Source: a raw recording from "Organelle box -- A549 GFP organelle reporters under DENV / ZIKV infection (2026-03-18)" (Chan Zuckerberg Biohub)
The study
Live A549 human lung adenocarcinoma cells, each well carrying one GFP-tagged organelle marker, were imaged in 3D every 6 hours on a spinning-disk confocal, either uninfected or after Dengue or Zika virus was added.

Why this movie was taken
It is one of many fields in a survey of organelle markers under infection, and was not chosen for what it shows. It is from well D3, Zika virus condition, one of 8 fields from that well with this marker. Dengue (well C3) and uninfected (well B3) movies share the layout and fixed contrast. Left: GFP-tagged VPS35, a marker for retromer / endosomes, as a maximum projection that may not span the whole cell depth, shown with gamma 0.7; the brightest parts can saturate. Right: label-free phase of the same field, one plane. 0.353 µm per pixel. There are only 4 frames, at 0, 6, 12 and 18 h after the first; filming began a few hours after virus was added, dose not given. No channel reports which cells are infected. Cells can move, divide or detach unseen between frames. Bleaching, drift and focus are uncorrected. Fields of one well may overlap and are not independent replicates.

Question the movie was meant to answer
Do the distribution or brightness of the VPS35 signal, or the cells' shape and number, change over 18 h in the Zika virus condition, and if so, how?

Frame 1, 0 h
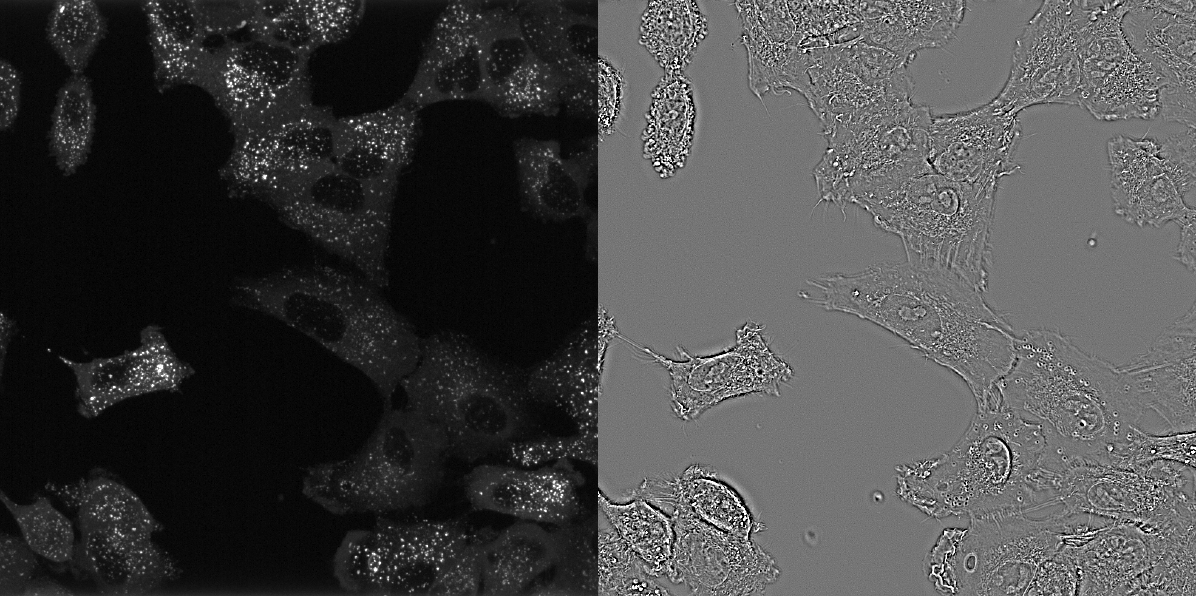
These A549 cells are running their endosomal recycling system, in which VPS35 is the scaffold of retromer. VPS35 joins VPS26 and VPS29 in the cytosol and, as known from other work, is recruited to endosomes by Rab7 and sorting nexins (PMC6031384). There retromer gathers receptors and transporters into tubules bound for the trans-Golgi or the plasma membrane, sparing them from lysosomes. Zika virus enters through endosomes, fuses when they acidify and then replicates on remodelled ER, so infection could disturb retromer early through entry traffic or later through membrane remodelling and cell stress.

At this point retromer looks mostly normally distributed: VPS35 marks many discrete puncta, probably endosomes, over a weak cytosolic haze that is largely excluded from the nuclei. In several cells the puncta crowd beside the nucleus, as expected where dynein gathers endosomes, while in others they are scattered and faint. This variation may reflect expression level or cell thickness, and cannot identify infected cells. Two cells at the edge of the lower island also carry a large VPS35-lined vacuole, about 3 to 6 µm across, just behind a ruffled leading edge. These are probably macropinosomes, gulps of fluid closed off by the ruffles, from which retromer would retrieve membrane proteins.

Most cells are flat, spread and attached in loose islands separated by bare substrate. One angular cell is still tethered to a neighbour by a thin process, and two compact cells joined by a narrow neck are probably recent daughters. No widespread rounding or vacuolation is evident, but virus is already present, so this is not an uninfected baseline.

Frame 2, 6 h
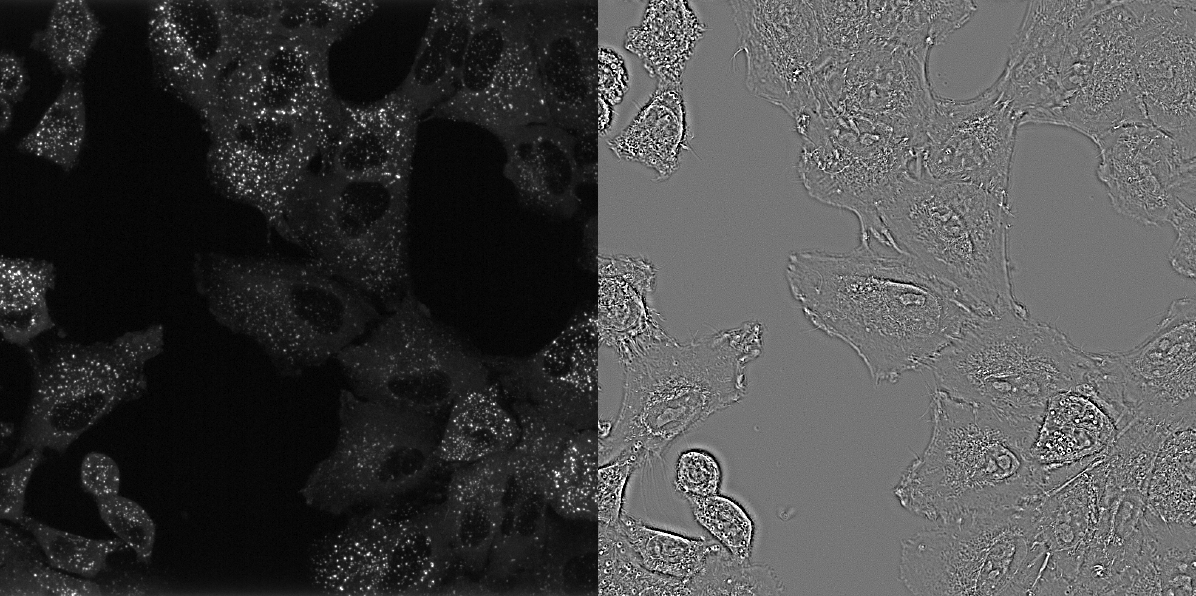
The cells keep spreading and crawling, raising the covered area from about half to just over 60% of the field, and retromer stays loaded on endosomes: VPS35 still forms discrete puncta over a weak cytosolic haze, with no general loss into the cytosol. The two VPS35-lined vacuoles of 0 h are gone, and the edges in front of them have flattened from ruffles into thin sheets. This fits macropinosomes that have shrunk or matured as ruffling stopped.

The angular cell, if I have followed it correctly, has flattened into a broader sheet, nearly doubling its area while its mean VPS35 signal halved, and its crowded, bright puncta are now more evenly scattered. Endosomes probably spread out as the cell thins, which also reduces their overlap in the projection, so this need not mean less VPS35 on each membrane. A compact, equally bright cell now at the field edge could instead be the angular cell. The dim central cell has replaced its tapered end with a broad leading edge, suggesting actin-driven protrusion; its VPS35 was already fine and dim at 0 h and has not changed.

Two small, rounded, touching cells near the lower left are probably new daughters, although no division was caught. Another compact cell with bright puncta now sits among flat, dim cells of the lower island. Rounding remains confined to a few such cells, with no widespread detachment. Zika may be replicating by now, but nothing here separates its effect from ordinary migration and growth.

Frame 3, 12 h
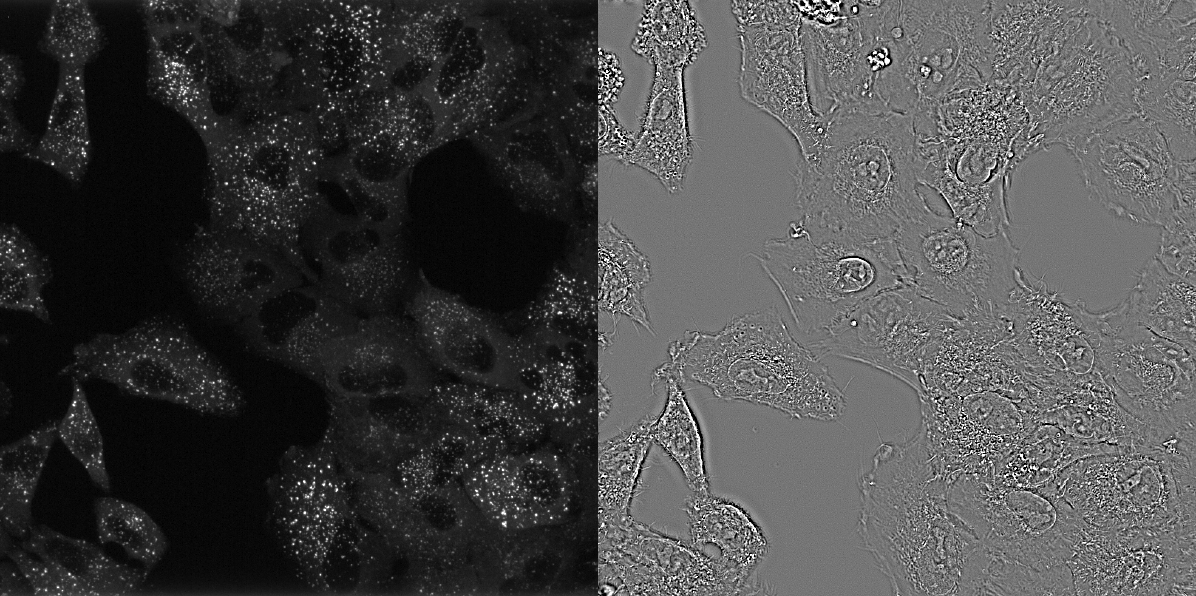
The cells keep rearranging by migration and spreading, while retromer remains on endosomes. At the lower left, the two small rounded cells seem to have reattached as a spindle-shaped cell and a broader one, which fits daughters respreading after division, though 6 h gaps leave their identities uncertain. The cell I took for the angular one has probably crawled into the bare gap, its nucleus shifting by about 30 µm. The island beyond is more crowded, through migration, division or both: cells now cover about 71% of the field, the small bare bay between the upper cells has closed completely, and the larger opening has become a pocket ringed by cells.

VPS35 still differs sharply between neighbours: some cells carry coarse, bright puncta and others fine, dim ones, some gathered beside the nucleus. This contrast was present earlier, so expression level or cell thickness explains it as readily as infection. The compact bright cell seen among the dim cells of the lower island at 6 h is no longer distinct; it may have flattened or moved.

Small clusters of refractile round bodies now lie on the upper island. Two of them hold a smooth GFP signal, about twice that of the adjoining cytoplasm, with few distinct puncta, so they are probably remains of VPS35-GFP cells that have died, lying on the sheet or engulfed by it. Widespread detachment is absent, and no clear Zika effect on retromer has emerged.

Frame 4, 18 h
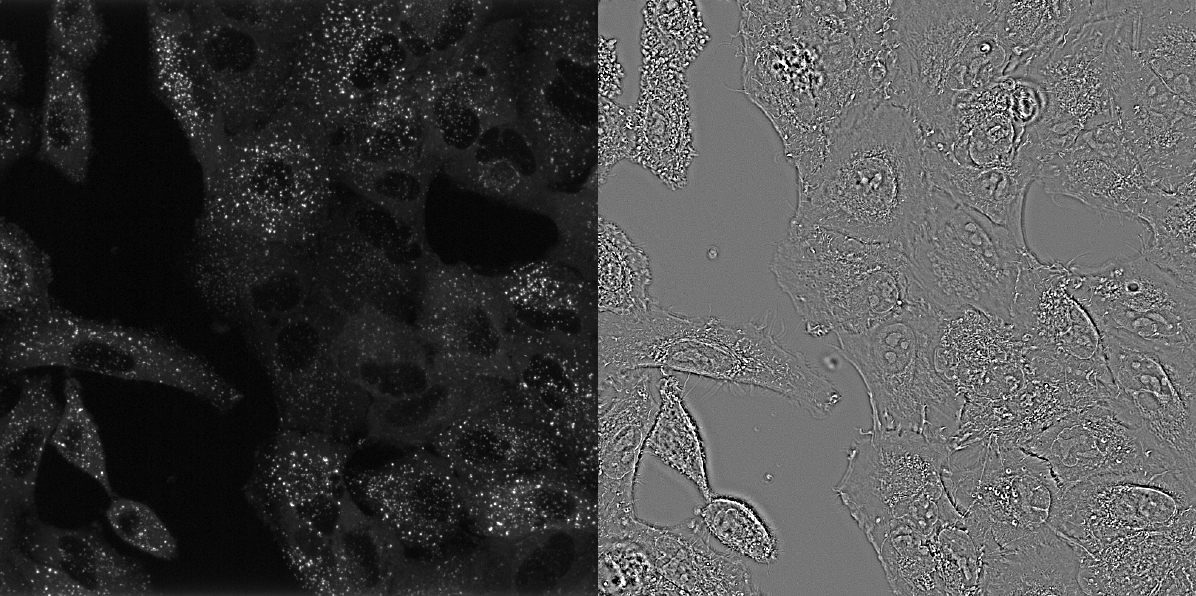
The sheet of cells is closing its gaps while retromer stays on endosomes. The enclosed bare pocket has shrunk by more than half, from about 2,200 to 950 µm², as bordering cells spread into it, and the sheet's free edge has advanced. The angular cell has probably reversed, moving its body and nucleus back toward the cells on its far side while its old tip stays anchored, drawing out a long tail fringed with fine fibres. One presumed daughter has compacted into an oval joined to its spindle-shaped neighbour by a thin neck, so the respreading I inferred at 12 h did not last.

VPS35 puncta look somewhat dimmer in several central cells, but these cells occupy a region that was already fine and dim at 0 h, and puncta remain coarse and bright in others. The cytosolic haze there has not faded, which argues against simple bleaching; thinning, focus or less retromer on each endosome remain possible. Beside the pocket, one flat cell has a deeply notched nucleus, and its VPS35 puncta form a ring 12 to 15 µm wide in the notch, where puncta were already gathered earlier. In other A549 work Zika replication membranes collect on one side of the nucleus at the microtubule-organizing centre (PMC13288479), so this could be an infected cell, but lobed nuclei and juxtanuclear endosomes also occur without virus.

Refractile clusters now lie over a few cells, perhaps dying fragments or vacuoles; VPS35 does not visibly ring these clusters. Over 18 h, cells rearrange without widespread loss, and without infection labelling no retromer change here can be assigned to Zika.

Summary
Retromer, scaffolded by VPS35, is known to load onto endosomes and return receptors and transporters to the Golgi or plasma membrane before lysosomes can degrade them. Zika virus enters through endosomes, then replicates on ER membranes, so it could disturb retromer early or late. At 0 h, VPS35 marked discrete puncta, probably endosomes, over a weak cytosolic haze in loose islands of flat cells, and lined two large vacuoles, probably macropinosomes, behind ruffled edges. By 6 h, these vacuoles and ruffles had gone and cells had spread; the presumed angular cell had flattened and its puncta looked more evenly scattered. Two small rounded cells, probably daughters, lay in contact. By 12 h, these had become a spindle and a broader cell, a bay in the upper island had closed, and refractile clusters had appeared there. By 18 h, the enclosed gap had shrunk by more than half, one presumed daughter had compacted, and one cell by the gap held a ring of puncta in its notched nucleus. VPS35 remained punctate throughout, with coarse and fine patterns in neighbouring cells.

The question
This movie answers the question partly. VPS35 stays on puncta in all four frames, at an unchanged density of about 70 per 1,000 µm² of cell, without general dispersal into the cytosol or collapse into one cluster; large VPS35-lined vacuoles were clear only in two cells at 0 h. The dim, fine pattern of the central cells was already there at 0 h. Across the field the median punctum dimmed by about 16% over 18 h, while the haze hardly changed after 6 h. Two other fields of the Zika well dimmed by 16 to 21%, three uninfected fields by 0 to 9%. This may hint at less retromer per endosome, but with one well of each, neighbouring fields and possible focus or thickness differences, it does not show a Zika effect. Cells cover 52, 62, 71 and 78% of the field at successive times, and nuclei rise from roughly 30 to a little over 40 by eye, through division or immigration, though neither was caught. Uninfected fields fill in at least as much. Widespread rounding or detachment is absent. Infected cells are unmarked and 0 h is already after virus addition.

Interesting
1. Refractile clusters appear on the upper island at 12 h and over a few cells at 18 h, one beside a nucleus. At 12 h two hold smooth GFP, so they are probably remains of dead cells, while the 18 h ones could be engulfed debris or vacuoles. Zika is known to cause vacuolation in other cells (PMC9555206), but similar clusters also occur in an uninfected field. Confidence in the clusters is high, in their identity low to moderate. Viral envelope staining with LAMP1, ER and caspase markers would test this.

2. One cell beside the pocket gathers VPS35 puncta in a nuclear notch from 6 h, and by 18 h they form a ring 12 to 15 µm wide. Endosomes may be displaced around a Zika replication centre, which in A549 cells gathers on one side of the nucleus (PMC13288479), or simply surround the Golgi and centrosome. Confidence in the ring is high, in a viral cause low; dsRNA or NS3 with centrosome and Golgi markers would distinguish them.

3. Cells bordering the gaps form smooth, concave edges at 6 and 18 h as the openings shrink. A contractile actin cable may assist crawling. Confidence is high for closure, low for the mechanism; actin and myosin imaging, with myosin or Arp2/3 inhibition, would test it.

